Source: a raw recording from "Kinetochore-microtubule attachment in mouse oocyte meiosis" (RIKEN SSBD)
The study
The authors ask how the stability of kinetochore-microtubule attachments is controlled in time and space during meiosis I in mouse oocytes, and examine Aurora B/C kinase, the phosphatase PP2A-B56, BubR1 and Cdk1.

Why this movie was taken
It is one recording from a set of oocytes expressing mEGFP-BubR1, either wild type or a mutant (called 3A in the archive). Which one this oocyte had is not recorded; "BubR1-CAD" in the file name is not explained. Left panel: confocal fluorescence, a maximum projection of 17 planes 1.5 µm apart, so depth is lost; green is mEGFP-BubR1, magenta is H2B-mCherry (chromosomes). Right panel: transmitted light, middle plane only. 0.068 µm per pixel, field 30 µm. 64 frames, about 15 min apart, 0 to 943.5 min; 14 are missing and black. The meiotic stage at the start is not recorded, and no treatment time is given. Whole-field jumps are probably re-centring. Images are smoothed, gamma 0.8, with fixed contrast per channel, so a weak channel can show mostly background; bleaching is uncorrected.

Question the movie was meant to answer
Where is the BubR1 signal relative to the chromosomes, and do its distribution and the chromosomes' arrangement change over time?

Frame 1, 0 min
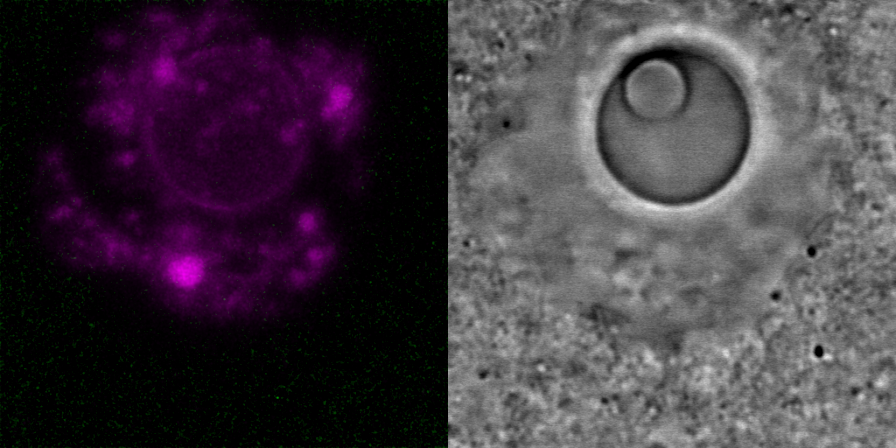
This oocyte is still in prophase I, with its nucleus, the germinal vesicle, intact. In transmitted light a smooth nucleoplasm about 23 µm across sits within granular cytoplasm and holds a dense nucleolus about 10 µm wide, itself containing a vacuole-like body. H2B-mCherry shows chromatin in scattered clumps, probably including clustered pericentromeric heterochromatin, and as a thin rim around the nucleolus. That rim resembles the "surrounded nucleolus" arrangement of oocytes close to meiotic competence. No separate condensed bivalents are visible.

When Cdk1 activity rises, mouse oocytes normally break down the nucleus, condense 20 bivalents and build a spindle without centrosomes. Homologous kinetochores must then attach to opposite poles. Aurora B/C phosphorylates kinetochore proteins and destabilizes attachments, which permits correction; PP2A-B56, recruited through phosphorylated BubR1, opposes this and stabilizes them. BubR1 also serves the spindle checkpoint. The experiment asks when BubR1 occupies kinetochores as the bivalents align, and whether the mutant differs; this oocyte's version is unknown.

For now mEGFP-BubR1 forms no foci on the chromatin. Its channel is very weak but not even: a faint haze fills the cytoplasm, while the nucleus is darker. The protein has therefore probably begun to accumulate but is kept out of the nucleus, away from kinetochores not yet assembled for division; cytoplasmic autofluorescence could contribute to the haze.

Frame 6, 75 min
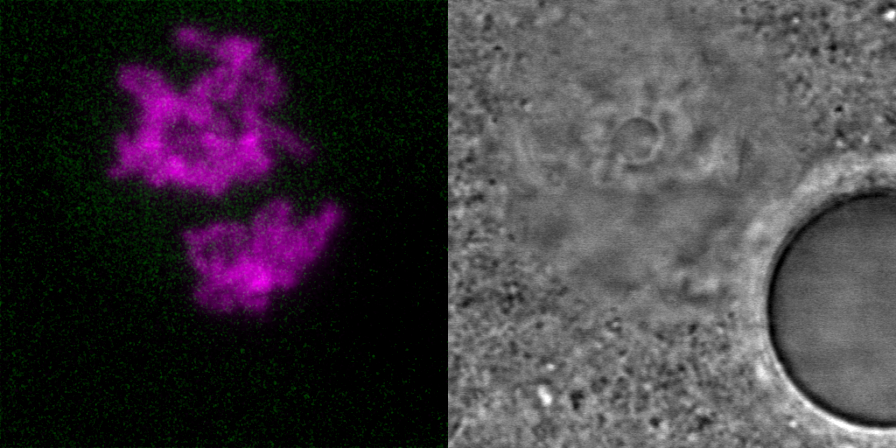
The oocyte has resumed meiosis: its nucleus broke down between 60 and 75 min. This implies rising Cdk1 activity, which normally disassembles the lamina, pores and nucleolus while driving chromosome condensation. Disassembly seems to begin inside. By 60 min the nucleolus had lost most of its optical density and the chromatin was thickening, although the nuclear boundary was still traceable; by 75 min the nucleolus is gone and no boundary is distinct in this plane. A ring about 3 µm wide amid the chromosomes is probably a nucleolar remnant.

The chromatin has compacted into two irregular masses with projecting arms. This is probably incomplete gathering of condensing bivalents rather than anaphase, since no alignment came first. Individual bivalents and a spindle are not resolved.

mEGFP-BubR1 reports the loss of the barrier. Up to 60 min its haze strengthens in the cytoplasm while the nucleus stays dark, so the envelope still excluded it; by 75 min the pattern has reversed, and the former nuclear region is about three times brighter than the cytoplasm beyond it. Continuing synthesis probably builds the pool and breakdown admits it, with fewer organelles or weak binding favouring this region. It is absent from the large smooth sphere, probably an injection oil droplet. It still forms no clear kinetochore foci, so entry precedes loading.

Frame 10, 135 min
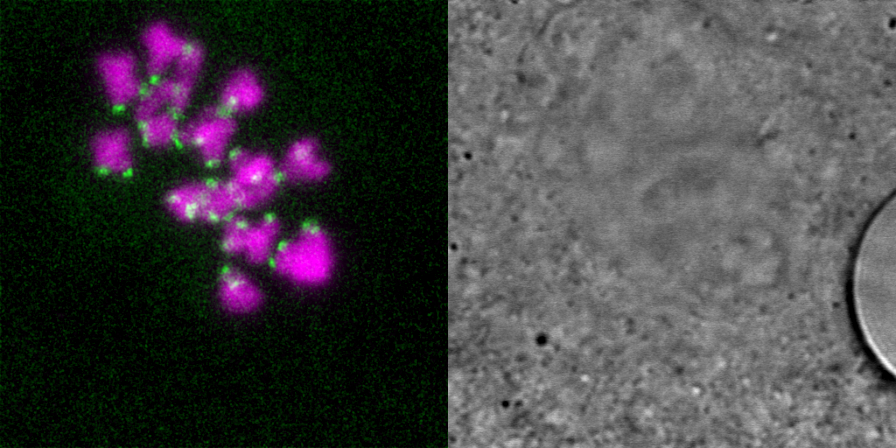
The oocyte has entered prometaphase I, and mEGFP-BubR1 has loaded onto what are almost certainly kinetochores. Discrete foci appear between 75 and 90 min, soon after nuclear breakdown, and remain on most chromatin bodies at 135 min. Such recruitment normally follows checkpoint-kinase activity at kinetochores lacking mature attachments, but localization alone reveals neither attachment state nor BubR1 version.

The chromosomes shorten and individualize: by 135 min the masses have resolved into compact bodies, though some still overlap or clump. Foci sit at their edges, as expected for telocentric mouse chromosomes. At 90 min many foci face inward while arms radiate outward, probably because early microtubules draw kinetochores inward and push arms out. The chromosomes now form a loose, elongated band, not a metaphase plate; bi-orientation cannot be judged.

A thin outline encloses the smooth zone at 105 min, although the nuclear barrier to BubR1 had already failed by 75 min. It is probably remnant envelope or surrounding membrane, in other words a shell that outlasts functional breakdown. It has largely faded by 135 min, and the nucleolar remnant is no longer recognizable.

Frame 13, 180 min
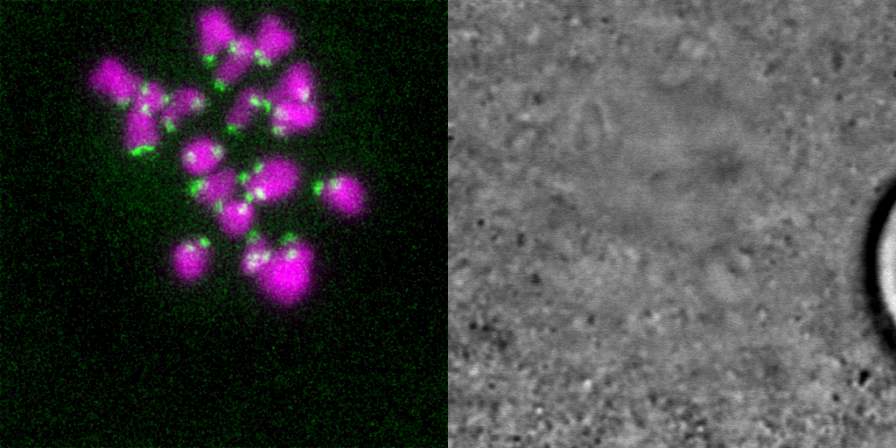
The bivalents are still in prometaphase I, and they have separated further rather than aligned. At 150 min many still formed a crowded central column; by 180 min they are dispersed into about 18 distinguishable bodies, close to the expected 20 given some overlap. Forming spindle microtubules probably push the arms outward as they grow among the chromosomes. The bivalents may be moving toward the ring-like "prometaphase belt" described in other mouse oocytes, but the projection cannot establish that shape.

mEGFP-BubR1 stays on nearly all resolved chromosomes without obvious loss, as expected while mature attachments are scarce. Several bivalents now show foci at opposite ends, consistent with separated homologous kinetochores, yet their axes point in many directions. Others keep their foci on one side, often facing inward. On one left-hand bivalent the signal forms a short terminal bar, perhaps neighbouring or stretched kinetochores. Opposed foci alone do not prove bi-orientation.

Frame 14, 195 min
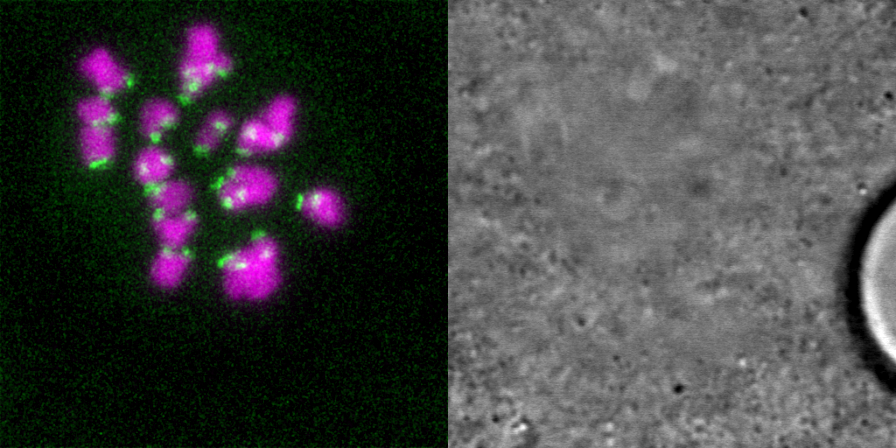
The oocyte remains in prometaphase I, and its bivalents are rearranging relative to one another without forming a metaphase plate. Beyond a shared drift, four bivalents that lay in a staggered central group now form a file, and a gap has opened between them and the large body to their right. The upper bivalents have instead drawn together. These mixed movements over about 15 min probably reflect growing spindle microtubules and motors pushing and pulling on arms and kinetochores. Many peripheral bivalents keep their kinetochores inward and arms outward, which is compatible with a developing prometaphase belt, but the projection could exaggerate both the file and the gap.

mEGFP-BubR1 persists on nearly all resolved bivalents, without general loss. The left bivalent's terminal bar remains, and the isolated right bivalent now has a short bar facing inward. These could be sister kinetochores seen edge-on, or kinetochores stretched by microtubule contact; attachment cannot be distinguished.

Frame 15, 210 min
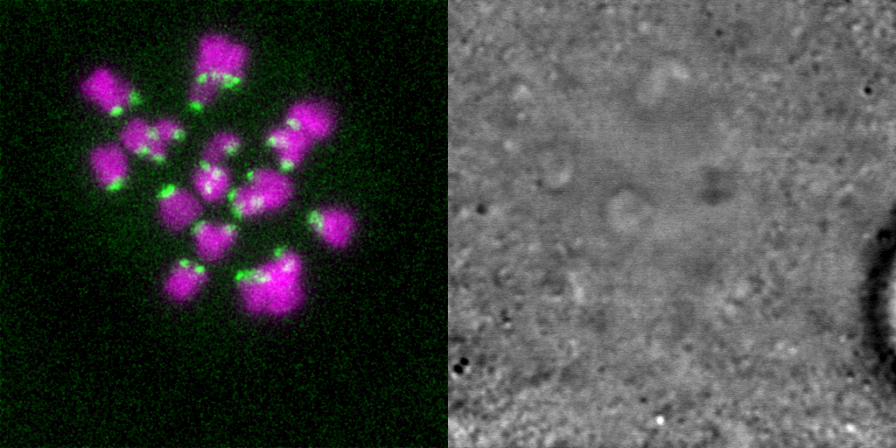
The bivalents are still in prometaphase I and keep changing neighbours, so the file seen at 195 min did not last. After allowing for shared drift, two of its four members shifted about 2-3 µm toward the large body on their right, largely closing the gap, while the other two stayed nearly in place. On the left, the upper of two stacked bivalents moved inward to join its neighbour, leaving the one with the terminal bar alone. Such uneven movements suggest local microtubule and motor forces acting on individual bivalents, although depth movements are hidden.

mEGFP-BubR1 persists on nearly all resolved bivalents. Many peripheral kinetochores still face inward, including a row along the inner edge of the upper chromatin, which supports a developing belt without proving it. The isolated right bivalent's short bar now looks like a broader patch, and the left bar is more compact. Tilting kinetochores or changing microtubule pull could each explain this; stable bi-orientation is not shown.

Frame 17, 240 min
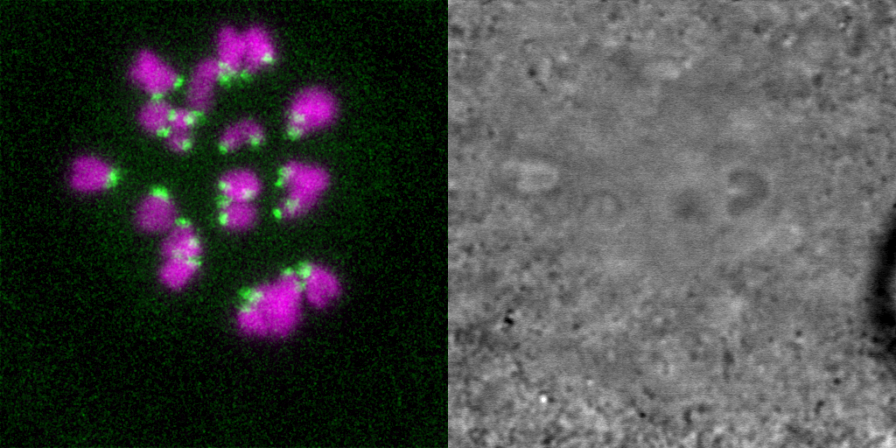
The bivalents are still in prometaphase I, and rather than gathering onto a plate they stay dispersed. The group's longest dimension holds at about 21-22 µm and its narrower one changes by only about 1 µm, yet more bivalents now stand apart with clear space between them. They are therefore being redistributed within a region already set, probably by spindle microtubules and motors acting on arms and kinetochores, more than spread outward. Neighbour exchange continues: the two lowest left-hand bivalents come together by 225 min and stay joined, a curved central chain present at 225 min splits by 240 min, and the isolated right bivalent appears to join the large lower chromatin, although overlap in the projection could mimic contact.

mEGFP-BubR1 remains on nearly all resolved chromosomes without general loss. The outer left bivalent turns so that its kinetochores, previously at its lower edge, face the interior, matching many peripheral neighbours. This adds some support for a prometaphase belt, but bivalents still occupy the middle. A small arched central bivalent keeps foci at opposite ends, and a dim upper one looks elongated, perhaps stretched by opposing pulls. Their axes share no clear spindle direction, so stable bi-orientation remains unproven.

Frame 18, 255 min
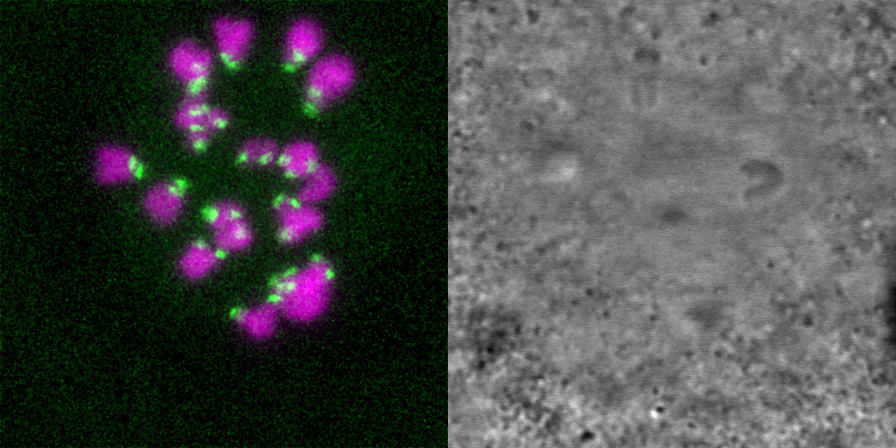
The bivalents remain in prometaphase I, but their arrangement is opening into a more ring-like pattern. The two crowded uppermost bivalents have separated from about 2 to nearly 5 µm apart. The central stacked pair has probably moved to the right, forming a curved row with the bivalent there, although 15 min gaps make identities uncertain. This leaves more open space centrally while the group's overall length changes little, so bivalents are being redistributed more than spread further. Spindle forces on arms and kinetochores probably drive this.

mEGFP-BubR1 persists on nearly all resolved bivalents. All four separate upper bivalents and both outer left ones now carry it on their inward side, strengthening the case for a prometaphase belt, although a lower cluster and the arched bivalent do not fit neatly.

The arched bivalent's foci have moved closer, from about 2.1 to 1.5 µm in projection. Reduced tension or tilting could explain this; sustained bi-oriented stretch is not shown. The elongated upper bivalent can no longer be identified, so its suggested stretching remains untested.

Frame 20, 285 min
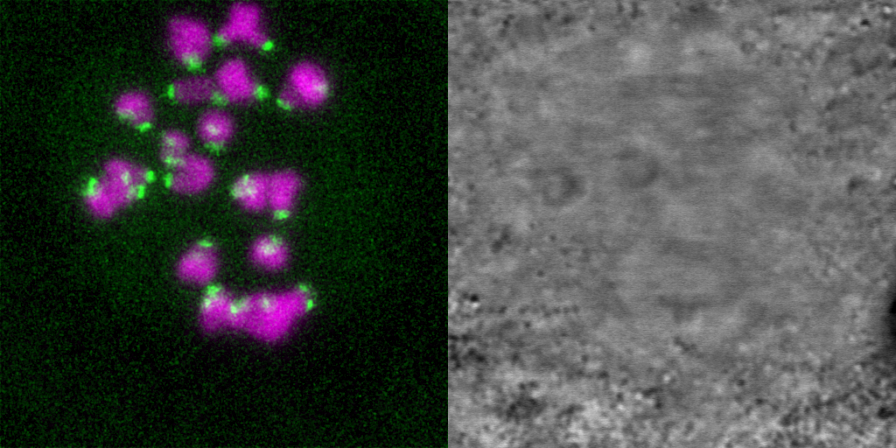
The bivalents are still in prometaphase I, and the ring-like opening seen at 255 min did not last. The upper space now holds several bivalents, while a new gap lies lower, between the left cluster and the right-hand pair. This weakens the earlier support for a stable prometaphase belt. The group's overall extent changes little, so spindle forces are probably still shuffling bivalents within it. With 30 min between views, most cannot be traced individually.

mEGFP-BubR1 stays at kinetochores without general loss, but its orientation is more mixed. The left cluster now carries signal on its outer as well as inner side, whereas several lower bivalents still face inward. A dim, elongated upper bivalent has foci at both ends, about 3 µm apart, and its brighter neighbour also appears to have opposed foci. Their roughly parallel axes could be early bi-orientation along a shared spindle axis, but one focus between them may belong to either bivalent, and others do not follow that direction.

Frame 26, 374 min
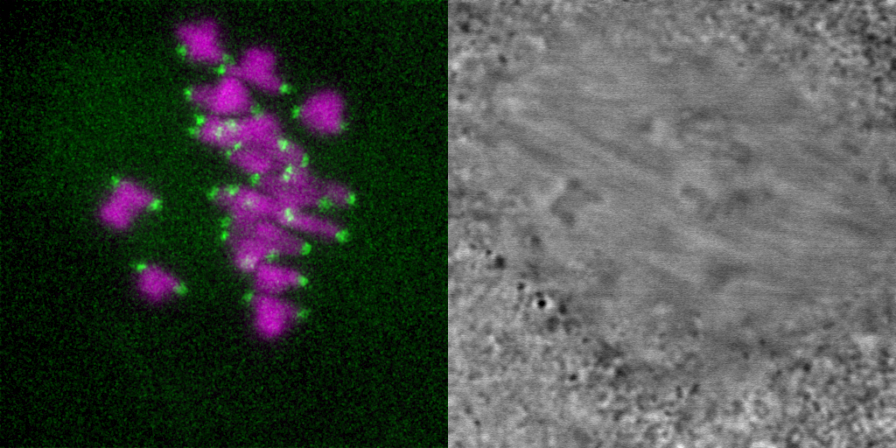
The bivalents are becoming bi-oriented along a shared spindle axis. The change is abrupt: by 300 min several have stretched, with mEGFP-BubR1 foci at opposite ends and parallel axes, one dim bivalent spanning about 5 µm. This supports the early bi-orientation suspected at 285 min. Fine striations in the clear zone, probably spindle fibres, run along the same axis, and both tilt together by 329 min. Opposing kinetochore microtubules probably now pull homologues apart while chiasmata hold them together.

Other bivalents first scatter. As the axis appears, the set lengthens along it from about 16 µm at 285 min to about 28 µm at 314-329 min, with outliers far toward both poles; they are probably carried poleward as the spindle becomes bipolar and elongates. Congression then brings the set back to about 16 µm by 374 min. The distant right-hand outliers are no longer isolated by 344 min, but at 374 min two bivalents still sit well to the left and one just outside the band on the right. The band is a long, staggered plate in the making.

mEGFP-BubR1 marks aligned and unaligned bivalents with similar brightness, now mostly as compact end-foci. On average the foci are about a fifth dimmer at 374 min than at 300-314 min, while the diffuse pool keeps rising. Partial release as attachments mature would fit, though overlap and bleaching could contribute; bi-orientation clearly does not remove it.

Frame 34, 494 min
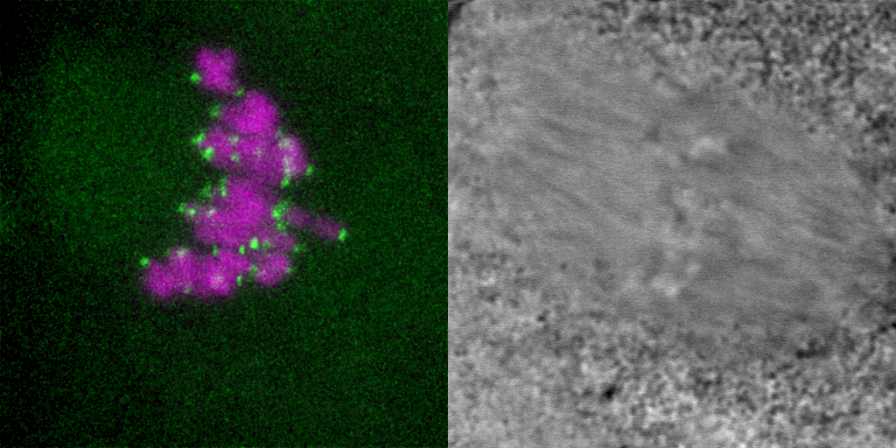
The bivalents are completing congression, but the plate stays loose and keeps rearranging. The two outliers on the left reach the band between 389 and 434 min, and the one on the right joins by 449 min. The group shortens from about 21 to 17 µm, probably as kinetochore pulling and pushing on arms bring bivalents toward the spindle equator. The fibre-streaked clear zone still spans both sides of it.

The gathering is not steady. A gap divides the chromatin at 479 min and closes by 494 min, when a lower row extends toward the left pole. A thin bivalent juts rightward with mEGFP-BubR1 at its leading tip, probably stretched by poleward pull. Overlap now obscures most other axes, so bi-orientation of the whole set is unproven.

mEGFP-BubR1 remains on many kinetochores, but its foci dim by roughly another fifth over this interval while the diffuse pool grows. That pool is brighter in the clear spindle zone than in the granular cytoplasm beside it, probably because organelles are excluded there. Partial release on alignment is plausible, since a growing pool argues against bleaching as the whole cause, but overlap is not excluded. No homologues separate, about seven hours after nuclear breakdown. An unsatisfied checkpoint could explain this, but BubR1 presence alone does not show it.

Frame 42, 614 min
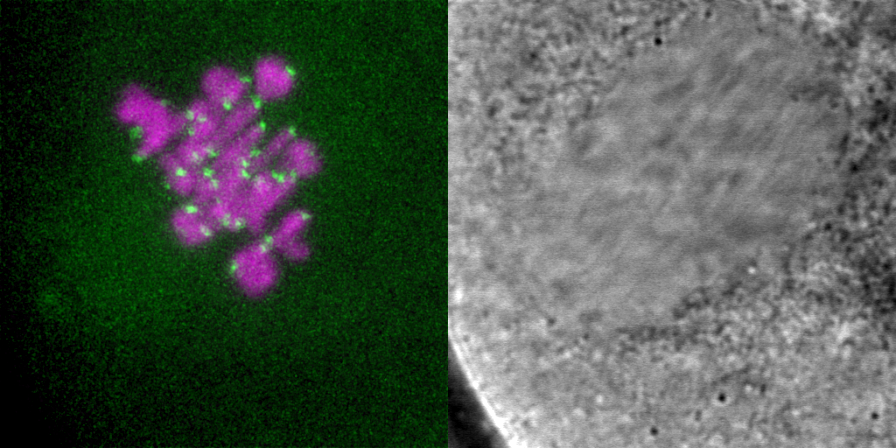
The bivalents hold a bi-oriented but loose arrangement on the spindle and have not separated, roughly nine hours after nuclear breakdown. The thin one that projected rightward no longer stands out at 509 min, probably drawn back toward the equator. The gap reopens at 509 min and narrows by 539 min. The group stays about 16-18 µm long, so congression has not tightened it into a flat plate. Rounded bivalents still lie at its margins, including toward both poles.

Between 554 and 614 min the bivalent axes and spindle striations turn together by roughly 50°, so chromosome orientation follows the spindle. The visible oocyte edge moves from above left to below left, in the same sense, so the whole oocyte probably rolled; independent spindle rotation is less likely. Rolling could also make the plate look thicker.

mEGFP-BubR1 persists as foci, many at opposite ends of axis-parallel bivalents, and their dimming has levelled off even though the diffuse pool keeps growing. Alignment still has not cleared it, but this neither proves an active checkpoint nor reveals which BubR1 version is present.

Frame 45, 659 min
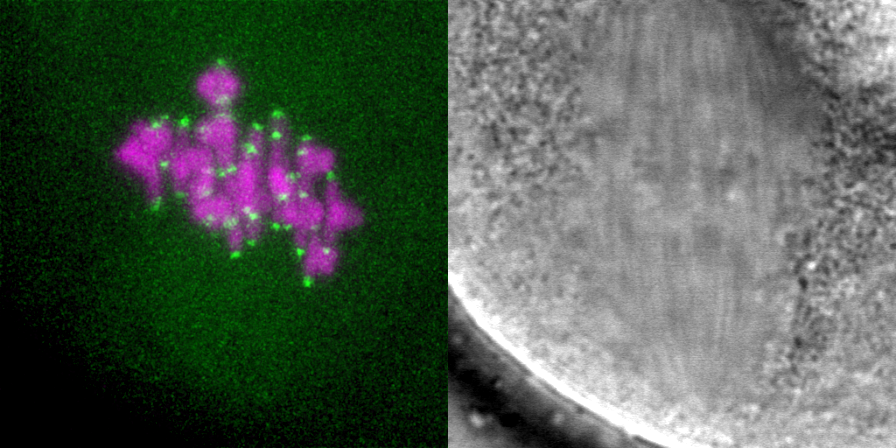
The bivalents remain bi-oriented in a loose plate, and the spindle turns while they stay unseparated, nearly ten hours after nuclear breakdown. Bivalent axes and spindle fibres swing together by roughly 50°, mostly by 644 min, in the same sense as the earlier turn. The visible oocyte edge seems to turn less. Further rolling is likely, but the spindle may also be rotating relative to the cortex, which weakens my preference for rolling alone. The fibres now taper toward the nearby cortex, although the chromosomes are little nearer to it.

One of the two bivalents on the upper polar side merges with the plate by 644 min, while the other stays outside, so congression is incomplete. The plate still slants and is staggered along the axis.

mEGFP-BubR1 foci now fringe both poleward faces, many at tips of drawn-out chromatin, supporting opposing pulls on homologues held by chiasmata. BubR1 thus persists on apparently stretched bivalents, but neither attachment stability nor checkpoint activity is measured here.

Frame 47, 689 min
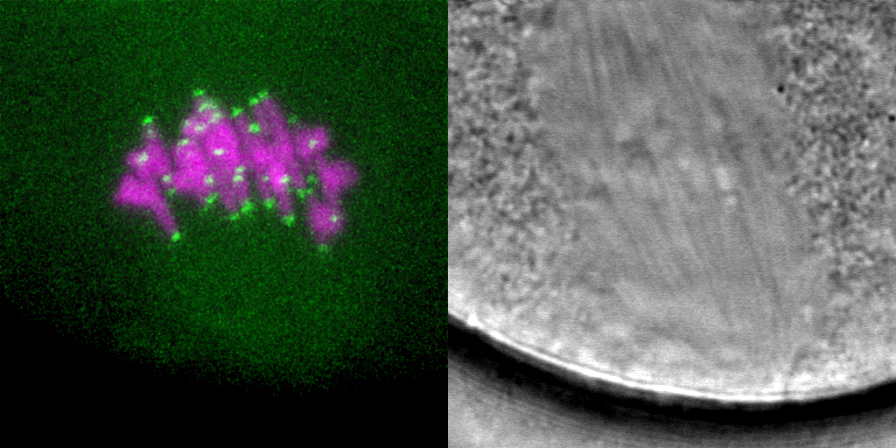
The last isolated bivalent has joined the plate, so congression is nearly complete, yet homologues still have not separated, just over ten hours after nuclear breakdown. By 674 min its chromatin has moved in from the polar side, although an mEGFP-BubR1 focus still tips a projection there. Opposing kinetochore pulls and pushing on arms probably brought it toward the equator. The set shortens along the spindle axis while staying about 17 µm wide. It becomes a bowed plate whose marginal bivalents trail toward the near cortex; one on the left is drawn into a tail with BubR1 at its tip, consistent with poleward pull.

Plate, spindle fibres and oocyte edge now turn in the same sense, the fibres by roughly 20°. This restores some weight to whole-oocyte rolling, and the chromosomes are not clearly closer to the cortex.

mEGFP-BubR1 still fringes both poleward faces, so its persistence no longer depends on obvious outliers; whether any attachment remains uncorrected, or the checkpoint active, is not shown.

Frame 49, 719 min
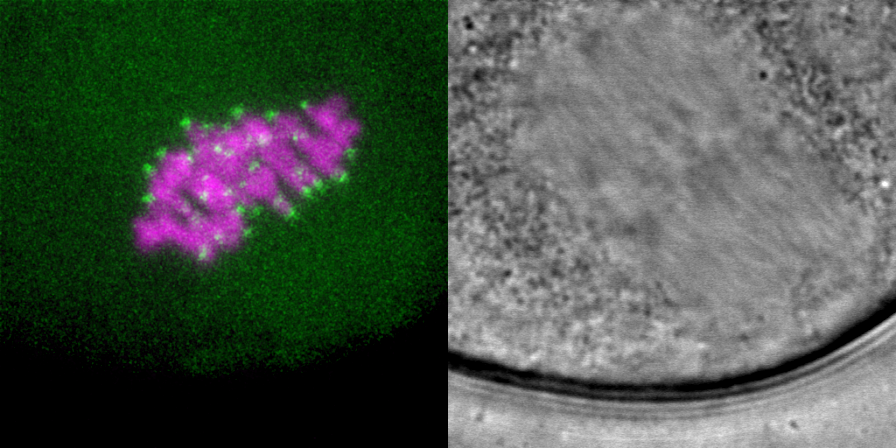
The bivalents have drawn into a straighter, more even metaphase plate, and the homologues still have not separated, about 10.7 hours after nuclear breakdown. The left tail and the trailing right-hand bivalent have been taken into the band. The band keeps a length of about 16 µm but loses its bow, and narrow gaps between its bivalents run parallel to the spindle fibres. Balanced poleward pulls, with pushing on the arms, probably brought the marginal bivalents to the equator, although tilt in the projection could also flatten the outline.

mEGFP-BubR1 foci still line both poleward faces, as expected for homologous kinetochores facing opposite poles. They are on average about a fifth dimmer than at 689 min, while the diffuse pool is steady, so bleaching is a poor explanation. Partial release as the plate tightens would fit, but a change of depth or tilt could do the same, and checkpoint silencing cannot be inferred.

Plate and fibres turn together by roughly 25-35°, and the oocyte edge swings in the same sense but by less. Rolling of the whole oocyte probably contributes without accounting for all of the turn, and the chromosomes have not clearly moved closer to the cortex.

